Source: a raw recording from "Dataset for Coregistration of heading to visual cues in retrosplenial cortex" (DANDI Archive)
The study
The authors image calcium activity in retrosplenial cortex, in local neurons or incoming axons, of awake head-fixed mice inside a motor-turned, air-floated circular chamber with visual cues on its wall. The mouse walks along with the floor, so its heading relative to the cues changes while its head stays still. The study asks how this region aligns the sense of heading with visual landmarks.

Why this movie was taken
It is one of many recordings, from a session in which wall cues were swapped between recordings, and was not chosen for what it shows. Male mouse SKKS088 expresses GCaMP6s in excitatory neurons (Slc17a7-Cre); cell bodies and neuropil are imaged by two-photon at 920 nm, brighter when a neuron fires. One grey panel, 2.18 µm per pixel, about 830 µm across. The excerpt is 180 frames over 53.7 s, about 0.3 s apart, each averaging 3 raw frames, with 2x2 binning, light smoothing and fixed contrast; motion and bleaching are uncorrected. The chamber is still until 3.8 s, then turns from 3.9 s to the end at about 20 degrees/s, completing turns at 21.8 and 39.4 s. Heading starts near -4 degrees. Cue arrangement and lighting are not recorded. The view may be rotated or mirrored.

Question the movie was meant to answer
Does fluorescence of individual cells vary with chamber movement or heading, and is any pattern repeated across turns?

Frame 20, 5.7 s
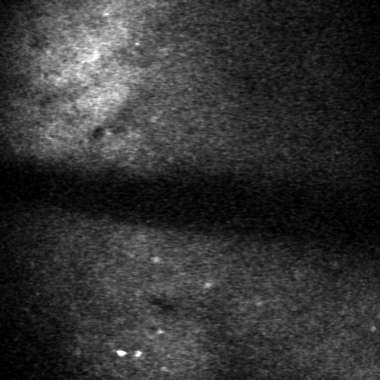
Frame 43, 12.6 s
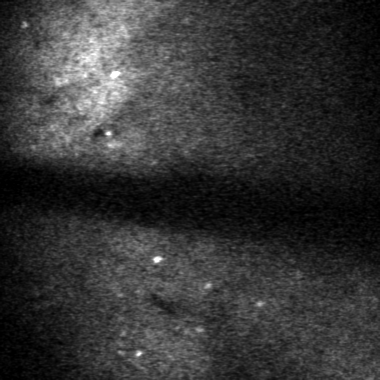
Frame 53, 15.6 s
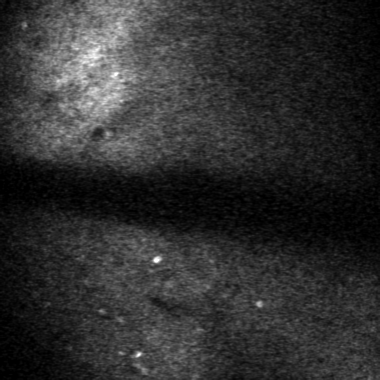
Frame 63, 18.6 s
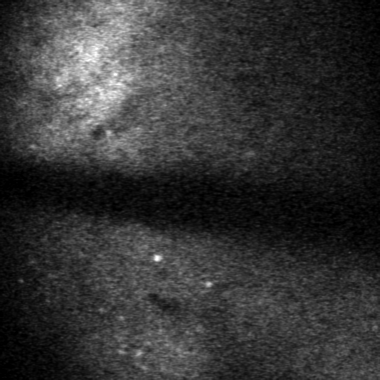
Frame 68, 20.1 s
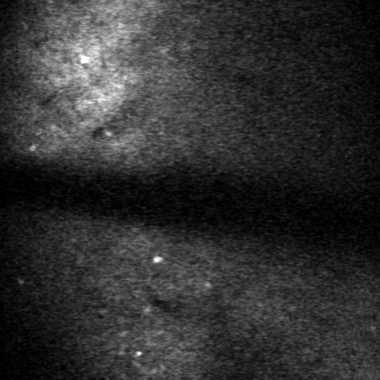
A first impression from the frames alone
The pair's partner may have two preferred headings roughly opposite each other, rather than no tuning. The summary set this neuron aside because it fires at many headings. Its bright periods fall into about two groups per lap. One is near 26-79 degrees (about 5.4-8 s, 22.8-27 s, 42-44 s). The other is in the opposite half: about 128-255 degrees on lap one, about 214-300 on lap two, and from about 245 to the end of the recording on lap three. The group centres are very roughly 180 degrees apart. Bidirectional direction cells have been reported in rat retrosplenial cortex in two-fold symmetric environments, and cue arrangement here is unknown. A single-peak lap correlation would miss such a cell. Weaknesses: the second group starts later on each lap, the cell also fires near 299-335 degrees, there are only three laps, and a behavioural rhythm of about 9 s would look the same.

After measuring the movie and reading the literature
Neuron's two opposite "preferred headings" are not established
A mouse brain cell that seemed to fire at two opposite headings does not do so reliably over three laps; its activity partly follows jitter of the brain image, perhaps a sign of movement, but that jitter does not explain away the weak two-heading pattern.

A retrosplenial neuron firing at two opposite headings would be notable here, because the Methods describe four different quadrant stimuli in remapping sessions, hence no two-fold symmetry. What speaks against a clear answer comes first: the cell is one of 60, seen for under three laps, and cannot be identified in another movie.

The activity is real: a bright cell at (138,353), with large calcium-like changes, no repeated frames and drift of about one pixel. A bout near 25-75 degrees recurs on three of three laps. A clear opposite bout appears on two of three; lap one instead has bouts at 128, 155, 205 and 298 degrees.

The proposed circular-shift test (p=0.000) is not valid, because at constant rotation heading is simply time. Rolling laps independently gives p=0.034-0.060, and the paper's flip score gives 0.44. Predicting each lap from the others fails (R2 -0.08), although 20 of 20 synthetic bidirectional cells pass and a single-peak version predicts the partner (R2 0.40). Seven of 60 cells are at least as extreme.

The cell does covary with jitter of the brain image. With active cells masked, r is 0.58-0.65 in four regions, among the top five of 60, and no time shift matches it (0 of 157); the partner shows 0.14-0.18. Jitter predicts held-out laps modestly (R2 0.19-0.27). The cell also rises with a distant neuron (r=0.67). Motion-coupled cells exceed chance in main and four of five other movies.

But jitter does not explain the two headings. It has no 180-degree component (p 0.72-0.84), and removing it leaves the cell's component at p 0.024-0.040, with four of 60 cells as extreme. Only six of 11 bout onsets lie near a jitter peak (p 0.06-0.19), and the correlation is weak without smoothing (0.28-0.32). I had claimed close bout matching; I withdraw it. A 9-9.5 s rhythm fits the remainder at least as well as heading, but so short a recording cannot separate them.

My reading is that irregular, partly state-coupled bouts fell near opposite headings by chance, helped by the short excerpt (about 60%). That jitter reflects movement or arousal is inferred; no running record is supplied. Weak tuning with variable gain (15%) and true bidirectional tuning (12%) remain open. Cells with a 180-degree component number 0-4 of 60 per movie, against three expected. Bimodal cells under symmetric cues are already in the source paper, and locomotion modulation of retrosplenial neurons is known (PMC7438634). Nothing new is established.

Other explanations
1. Bidirectional heading or landmark tuning: about 12%. For: bouts near 25-75 degrees on 3 of 3 laps, opposite on 2 of 3; p 0.024-0.060, surviving motion regression. Against: held-out R2 -0.077, flip score p=0.44 and lap 1, 4-7 of 60 cells as extreme; Methods describe four different quadrant stimuli in remapping sessions.
2. Weak tuning near 50 degrees with state-dependent gain: about 15%. For: recurrence on 3 of 3 laps. Against: no single-peak component (p=0.33), held-out R2 -0.03.
3. A roughly 9 s behavioural rhythm: about 8%. For: spectrum peak at 9.5 s, population peak at 10 s. Against: second peak at 4.5 s; cannot be separated from heading at constant speed.
4. Responses to quadrant features: about 4%. Against: 120-degree component p=0.53; bouts shift between laps.
5. Motion or focus artefact in the brightness itself: about 1%. Drift about 1 px, two-fold changes, nearby partner uncoupled. Axial movement was not measured.

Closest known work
Nearest for the claim, PMC10082791 (opened): bimodal RSC cells with symmetric cues; here four distinct quadrants and under three laps. What would be left as new is bimodality without cue symmetry, and this is not established.
Nearest for the favoured account, PMC7438634 (opened, passages): single mouse RSC neurons modulated by measured locomotion; here only image jitter, no run speed.
PMC9761682 (opened, passages): rat RSC tuning mirrors environment symmetry; freely moving, multicompartment.
PMC6055052 (opened, passages): model of bidirectional cells of Jacob et al. 2017 (itself not opened).
PMC8823706 (abstract only): angular head velocity in RSC; not a match at constant speed.

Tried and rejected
- Circular-shift null (p=0.000): invalid at near-uniform rotation; replaced by per-lap rolls and lap-out prediction.
- My earlier claim that bouts coincide with motion peaks: unmasked p=0.011, masked 6 of 11, p 0.06-0.19; withdrawn.
- My earlier claim that the 9-9.5 s sinusoid shows the remainder is not heading-specific: withdrawn, periods not resolved.
- Matching the pair in 535: field aligns (r=0.82), pair not identifiable.
- Cannot be run: still-chamber control (only 3.8 s), comparison with darkness, real running speed, other rotation speeds, more laps.
- Excerpting: under three laps makes chance opposite grouping likely and could have produced the pattern. The 3-frame averaging, smoothing and saturation alter bout shape and height but could not create two groups 9 s apart. Averaging also blurs fast motion, weakening the jitter proxy.

